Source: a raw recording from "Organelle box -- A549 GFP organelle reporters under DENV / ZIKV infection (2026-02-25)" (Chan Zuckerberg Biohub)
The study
Live A549 human lung adenocarcinoma cells, each well carrying one GFP-tagged organelle marker (EDC4, MAP1LC3B, NCLN, ATP1B3 or GOLGA2), were imaged in 3D every 6 h on a spinning-disk confocal in two uninfected wells, a Dengue-virus well and a Zika-virus well.

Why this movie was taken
It is one of 9 fields from the Dengue well (C4) with the ATP1B3 marker, part of a systematic collection; it was not chosen for what it shows. Left: GFP-tagged ATP1B3, a plasma membrane marker, as a maximum projection that may not span the cells' whole depth (gamma 0.7, fixed contrast, brightest parts can saturate). Right: label-free phase of the same field, one plane, reconstructed from brightfield. Scale 0.352 µm per pixel. Only 4 frames, at 0, 6, 12 and 18 h after the first; filming began a few hours after virus was added, dose not given. No channel reports which cells are infected. Cells can move, divide or detach unseen between frames. Bleaching, drift and focus are uncorrected. Fields of one well may overlap and are not independent replicates.

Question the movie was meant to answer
In a well given Dengue virus, do the distribution and brightness of ATP1B3-GFP, and the cells' shape, number and arrangement, change over 18 h, and if so how?

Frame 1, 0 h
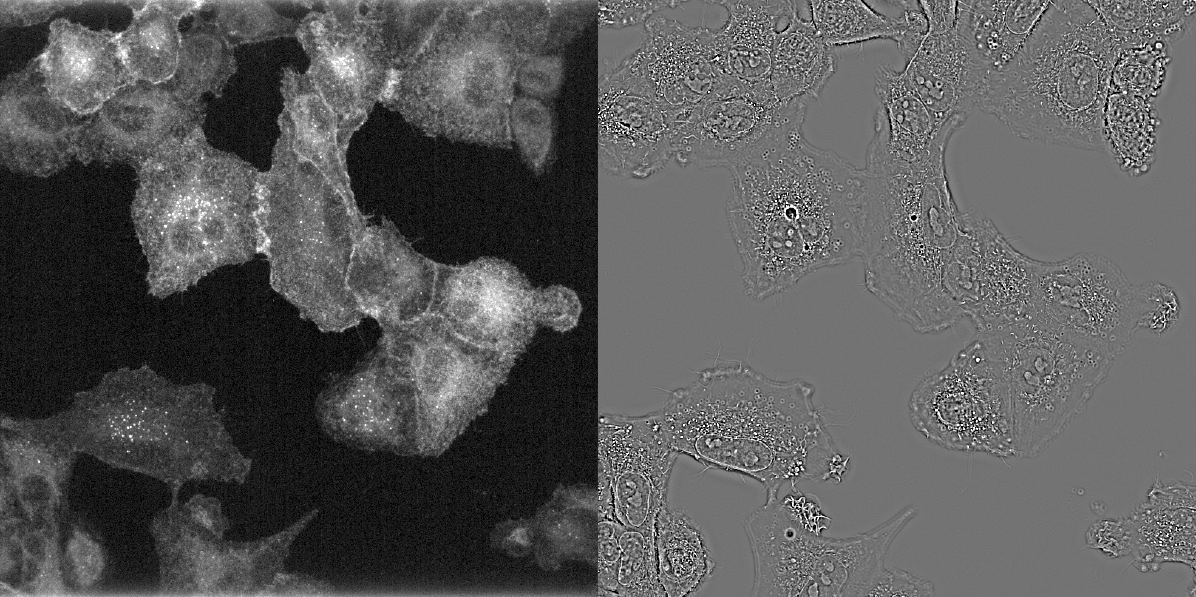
These A549 lung epithelial cells are spread in sparse islands, and their plasma membranes are reported by ATP1B3-GFP, the β3 subunit of the Na,K-ATPase. In animal cells generally, the β subunit helps the catalytic α subunit fold, and only assembled αβ pumps leave the ER (PMC8192048). The pump then travels through the Golgi to the surface, where it exports sodium, imports potassium, and is recycled or degraded through endosomes and lysosomes. Dengue virus enters by endocytosis, replicates on remodelled ER and leaves through the secretory pathway, so infection could disturb pump synthesis, delivery or turnover, or kill the cell.

At this point, some hours after virus was added, most cells look intact: they are flat, with clear nuclei and nucleoli, and ATP1B3 covers their surfaces and fine edge protrusions. The marker is strongest along cell-cell contacts, notably a ragged, bright seam where two neighbours probably overlap or interdigitate, stacking two membranes in the projection. Several cells also hold puncta near the nucleus, probably endosomes, lysosomes or other trafficking carriers. Expression differs between cells, though rounder, thicker cells also project more signal. The small crumpled lobes at some free edges are continuous with living cells and coated with ATP1B3, so they are probably ruffles or folded lamellae rather than dying cells; uninfected wells have them too. Two granular cells with blebbed rims may be poorly spread or stressed. Nothing here ties these features, or the puncta, to infection.

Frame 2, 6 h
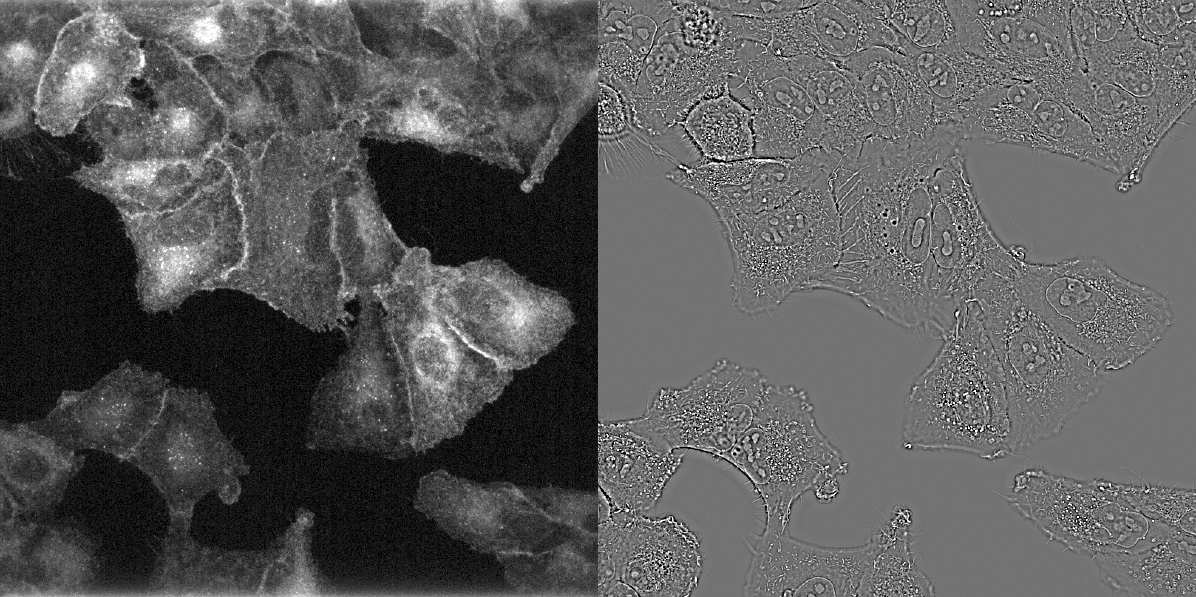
The islands are knitting into a more continuous epithelial sheet, the opposite of the cell loss expected from strong virus-induced killing. Cells have spread, moved or been added until the gaps below the upper island nearly closed. The ragged seam is now a thinner, continuous ATP1B3 line, perhaps because the loose overlap has tightened, although phase shows fine parallel lines across it, probably protrusions or folds still bridging it. Where one broad, punctate cell lay in the lower island, two cells now share a border; division is plausible, but arrival of a neighbour is possible.

ATP1B3 remains on surfaces and contacts. Some cells show a brighter juxtanuclear haze and, in places, fewer distinct puncta, consistent with pump in the Golgi or recycling endosomes, though thickness or focus could contribute. Two rounded cells have appeared in the upper island, one on fine fibres resembling retraction fibres; the one fully in view has no visible nuclear outline, so mitosis is likelier than detachment. The crumpled edge lobes have shifted or disappeared and new ones sit on the tips of cell extensions, as expected of ruffling or retracting margins. None of this identifies infection.

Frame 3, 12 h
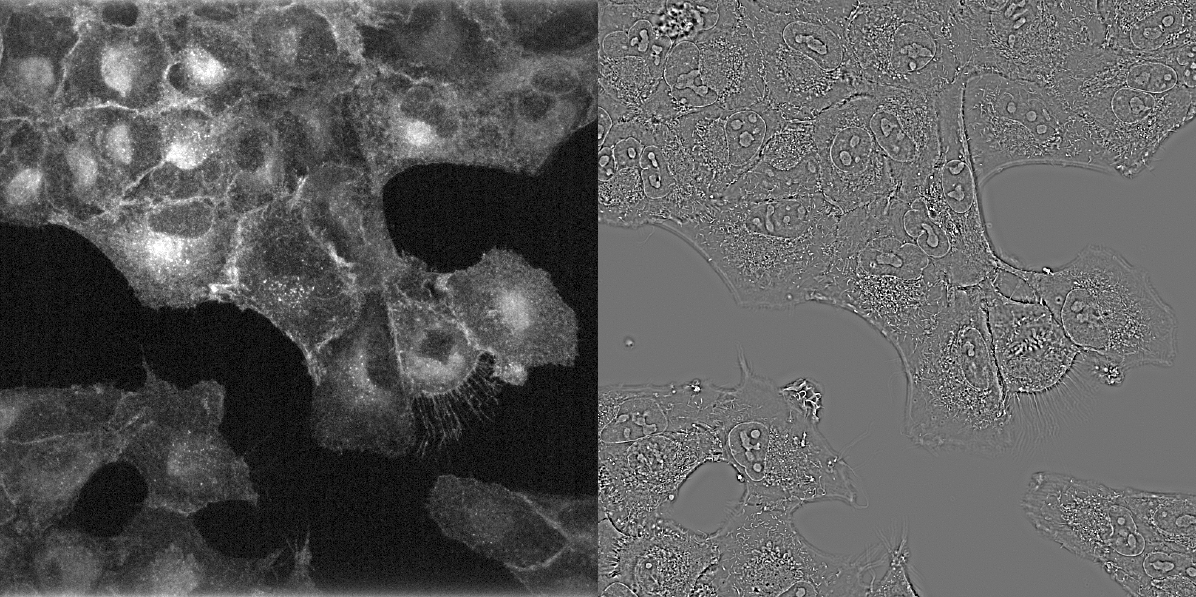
The upper island keeps packing into a sheet, and one cell is now plainly dividing. Near the edge of the island it has contracted, leaving ATP1B3-coated retraction fibres on the ground it covered. It has no nuclear outline; instead rod-like condensed chromosomes line up in a band, as in late prometaphase or metaphase, and ATP1B3-bearing membranes are excluded from that zone. Its surface and neighbour contacts stay labelled, so mitotic rounding has not stripped pump from the membrane.

Cells also fill the ground once crossed by the earlier retraction fibres, and their shared margin forms a smooth edge. The two rounded cells are no longer seen; flat cells with closely spaced nuclei occupy that area, so division and respreading fits better than detachment, although neither outcome was caught.

Many upper-island cells now hold compact ATP1B3 pools beside dark nuclei, probably Golgi or recycling endosomes drawn together. Dengue can gather ER beside the nucleus (PMC10754076), but uninfected wells show similar pools, so crowding or ordinary traffic may suffice. Contacts remain labelled, so the pump subunit has not generally left the surface.

The seam is broader and patchy again, so this contact is still remodelling. Beside it, one cell holds a juxtanuclear cluster of puncta, probably endosomes or lysosomes. Widespread cell loss is still absent.

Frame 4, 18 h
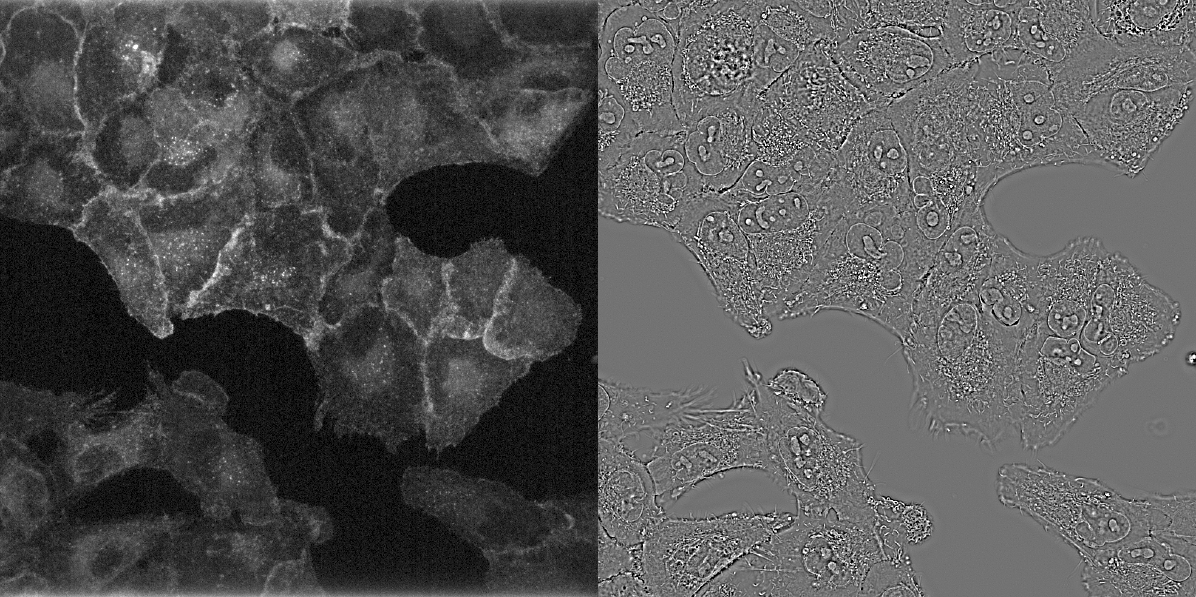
The cells have lost ATP1B3 signal throughout, not only from their interiors: since 12 h the typical cell signal and the brighter contacts have each fallen by about a third, and the brightest juxtanuclear pools by about half. Two other Dengue fields also dimmed over these 6 h, whereas three uninfected fields hardly changed, so ordinary bleaching, growth and crowding explain it poorly. In other work, Dengue-infected A549 cells had about half the normal ATP1B3 at 28 h, measured in a nuclear fraction that carried some membranes (PMC3966871), and Dengue represses host translation (PMC5225315). Reduced synthesis or faster turnover is therefore a reasonable guess, but one well and unknown infection leave a well or focus difference possible.

Against this dimmer background, scattered puncta replace most compact pools. Contacts still stand out, and the seam is again a continuous border, so part of the surface pool persists.

Flat, closely set cells with nuclei and ATP1B3-lined borders occupy the place of the cell that was in mitosis, consistent with completed division. In the upper island another cell shows condensed, rod-like chromosomes and no nuclear outline, so cells are probably still dividing. At the island's lower margin, two cells replace one broad cell, by division or a neighbour's arrival.

One upper cell holds coarse granules and bright ATP1B3 clumps, perhaps swollen endolysosomes or engulfed debris. Two small bodies at the lower island's edges are folded and wrinkled, more like edge lobes than dividing cells. Widespread loss is still absent.

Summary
ATP1B3 is the β3 subunit of the Na,K-ATPase. From other work, β subunits help the pump fold, leave the ER and reach the surface (PMC8192048), where it maintains sodium and potassium gradients. Here it labels cell surfaces, contacts, retraction fibres and internal pools.

At 0 h, sparse A549 islands had labelled contacts, a ragged seam, scattered puncta and ruffled edge lobes. By 6 h, the upper island had spread or gained cells, and two rounded, probably mitotic cells had appeared. By 12 h, cells filled that area, many held compact juxtanuclear ATP1B3, and a contracted cell on retraction fibres had its chromosomes lined up in mitosis. By 18 h, ATP1B3 had dimmed across interiors and contacts, compact pools were few, closely set cells occupied the mitotic cell's place, and another cell was probably in mitosis. The seam was ragged, thin, patchy, then continuous again, so contacts kept remodelling. Contacts stayed visible throughout, and cell cover rose from about 59% to 74% of the field.

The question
Yes for this field: ATP1B3 changed in brightness and distribution. The typical cell signal fell by about 40% between 0 and 18 h, mostly after 12 h, and contacts dimmed by a similar share. Compact juxtanuclear pools were common at 12 h and few at 18 h. Two other fields of the Dengue well lost about half their signal, while three fields from two uninfected wells lost none to about 13%. Bleaching under the same imaging is therefore an unlikely sole cause. The cells became more crowded and continuous, kept dividing and showed no widespread loss, much as in uninfected wells. The dimming is thus a candidate Dengue effect, and halved ATP1B3 has been reported in a fraction of Dengue-infected A549 cells (PMC3966871). It is not proven: there is one Dengue well, its fields are not independent, infected cells are unidentified, and a focus or well difference remains possible.

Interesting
1. ATP1B3 dimmed everywhere in the Dengue well between 12 and 18 h, but hardly in uninfected wells. Blocked host translation (PMC5225315) or faster degradation could lower the pump subunit while membranes stay intact. The dimming is clear, its cause uncertain. Replicate wells, a viral-antigen stain, photoconvertible ATP1B3 and a second membrane marker would test it.

2. Many neighbouring cells concentrated ATP1B3 beside their nuclei at 12 h, but few at 18 h. This could be a wave of Golgi export or endosomal recycling. Uninfected cells also show such pools, and relative to overall brightness they did not fade in two other Dengue fields, so this may be local. Golgi and Rab11 markers with frequent 3D imaging would test it.

3. The cell in mitosis at 12 h kept ATP1B3 on its surface and retraction fibres, and closely set cells with labelled borders stood there at 18 h. Daughters may reuse inherited pump at new contacts rather than wait for new synthesis; some β subunits also contribute to adhesion. Mitosis is seen, reuse is speculative. Imaging every few minutes with a nuclear marker and photoconvertible ATP1B3 could separate old from new protein.

4. A coarse granular body lay in the upper island at 6 and 12 h; at 18 h a nearby cell held similar granules and bright ATP1B3 clumps. It may have engulfed a dying neighbour, or have swollen endolysosomes. Confidence is low. Frequent imaging with LysoTracker, annexin V and a viral-antigen stain could distinguish these.

